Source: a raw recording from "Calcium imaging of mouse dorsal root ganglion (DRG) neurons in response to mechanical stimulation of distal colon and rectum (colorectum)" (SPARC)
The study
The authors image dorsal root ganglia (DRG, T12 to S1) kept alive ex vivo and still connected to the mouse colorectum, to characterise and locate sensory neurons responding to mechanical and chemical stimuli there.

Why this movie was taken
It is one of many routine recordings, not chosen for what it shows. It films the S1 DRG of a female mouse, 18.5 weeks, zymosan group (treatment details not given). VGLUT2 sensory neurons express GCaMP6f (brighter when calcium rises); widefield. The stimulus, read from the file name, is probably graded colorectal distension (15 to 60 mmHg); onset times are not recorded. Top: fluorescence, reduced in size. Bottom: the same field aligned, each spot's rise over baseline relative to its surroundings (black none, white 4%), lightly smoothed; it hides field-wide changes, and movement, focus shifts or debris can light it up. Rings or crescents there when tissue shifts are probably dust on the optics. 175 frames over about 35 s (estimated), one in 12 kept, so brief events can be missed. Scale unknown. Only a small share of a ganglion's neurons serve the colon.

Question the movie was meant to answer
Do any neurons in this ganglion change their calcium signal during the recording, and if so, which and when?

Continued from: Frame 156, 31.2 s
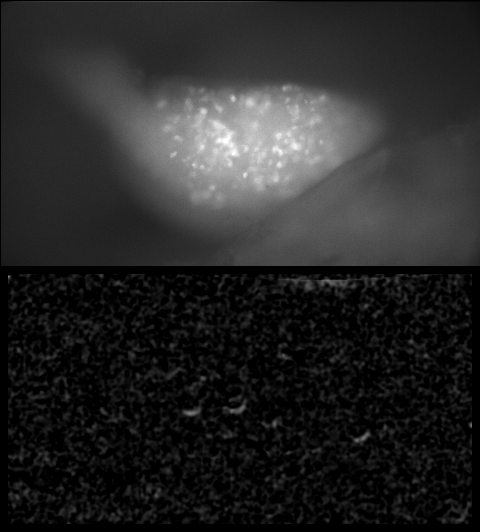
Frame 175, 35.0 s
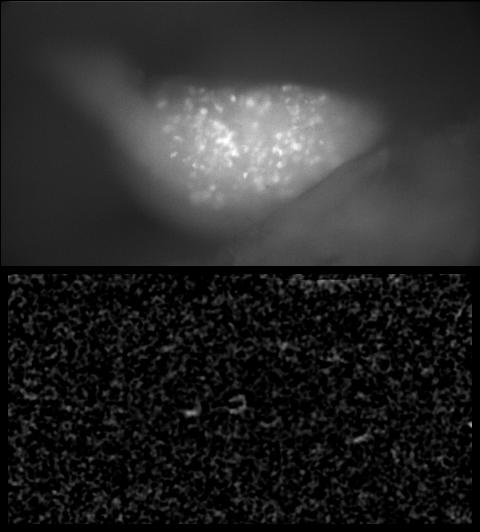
The ganglion stays at rest to the end, as expected if a series of four distension steps has finished, and no VGLUT2 soma in focus gives convincing evidence of firing. From 31.2 to 34.4 s the denser cluster's arcs stay on the same side and no fifth pull comes. By 35.0 s they have weakened slightly and one gains a faint opposite rim, but the tissue itself has hardly moved, and the final frame is grainier.

The ganglion remains a little short of its position in the first 6 s, a residual offset that probably reflects slow creep in the stretched nerve and its connective tissue. The somata at the lower tip stay dark without the pull, as expected if position sets their signal, though stretch-locked firing would also stop. The remaining specks flicker near noise.

Over the whole recording one neuron, in the denser cluster, changes its calcium independently of movement: clearly near 4.7 s, before the first pull, and probably again near 27.6 s. No sustained response to the pulls can be separated from the movement. That does not show the colonic afferents were silent: they may be few, out of focus or firing sparsely.

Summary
Sensory neurons in this S1 ganglion carry signals from the periphery to the spinal cord, and a minority serve the colorectum. In colonic afferents generally, stretch triggers spikes that can invade the soma, admit calcium and brighten GCaMP6f. Here many VGLUT2 somata glow steadily, and one, in the denser cluster, fires on its own: it brightens by about 3% from 4.2 s, peaks at 4.6 to 4.8 s and recovers by about 5.4 s.

The ganglion is still until 6.0 s. It is then pulled aside four times, at about 6.1 to 10.8, 12.6 to 17.4, 19.0 to 23.8 and 25.4 to 30.5 s, with rests of roughly 1.6 s between, and stays near rest to 35.0 s. The first pull moves it about half a soma width, the others about three-quarters. In a published version of this preparation distension comes as four 5-s steps of 15, 30, 45 and 60 mmHg (PMC6513768), so the pulls probably mark the stimulus.

Arcs, probably from dust on the optics, switch sides with each larger pull. About half the somata follow the movement by up to 2 to 3%, most brightening and some dimming, so displacement or refocusing probably explains them.

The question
Yes, one neuron changes its calcium: clearly at 4.2 to 5.4 s, and probably again, more weakly, at 27.4 to 28.0 s. The first event fills a soma-sized spot before the tissue moves; the second falls at the same place in the tissue during the fourth pull. A faint rise at 6.2 to 6.6 s coincides with movement and is uncertain. The first event precedes every pull and nothing similar occurs in the second or third, so ongoing discharge is likelier than a distension response.

No sustained response to the pulls can be separated from movement. The spots at the lower tip and upper border (12.9 to 17.3, 19.1 to 23.7 and 25.5 to 30.4 s) are mostly lost within about 0.4 s of each release. Brief, weak, deep or position-locked firing could be missed, and the pressures are inferred, not recorded.

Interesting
1. The ganglion's movement probably records the stimulus. Another S1 ganglion filmed under distension also moves in steps of about 5 s, whereas this ganglion during luminal flow does not. I am fairly sure of the timing, less of the pressures. Logging pressure with the images would test it. Whether any position-locked soma also fires needs a calcium-insensitive reference label or faster volumetric imaging.

2. One neuron seems intermittently active without a clear stimulus. The same place in this ganglion also flickers by 1 to 2% in the recording with luminal flow. Ongoing discharge after inflammation is possible, but one cell in one zymosan mouse cannot show it, and it may not serve the colon. Longer unstimulated recordings of retrogradely labelled colonic neurons in zymosan and saline mice, with lidocaine on the nerve as used elsewhere to silence incoming spikes (PMC11017743), would test it.

3. A different soma that brightens by about 2.5% late in the luminal-flow recording stays flat through all four pulls here. A mucosal afferent, which responds to flow but not distension, would behave this way; this is very tentative, because the flow times are unknown. Repeating both stimuli with recorded onsets would test it.

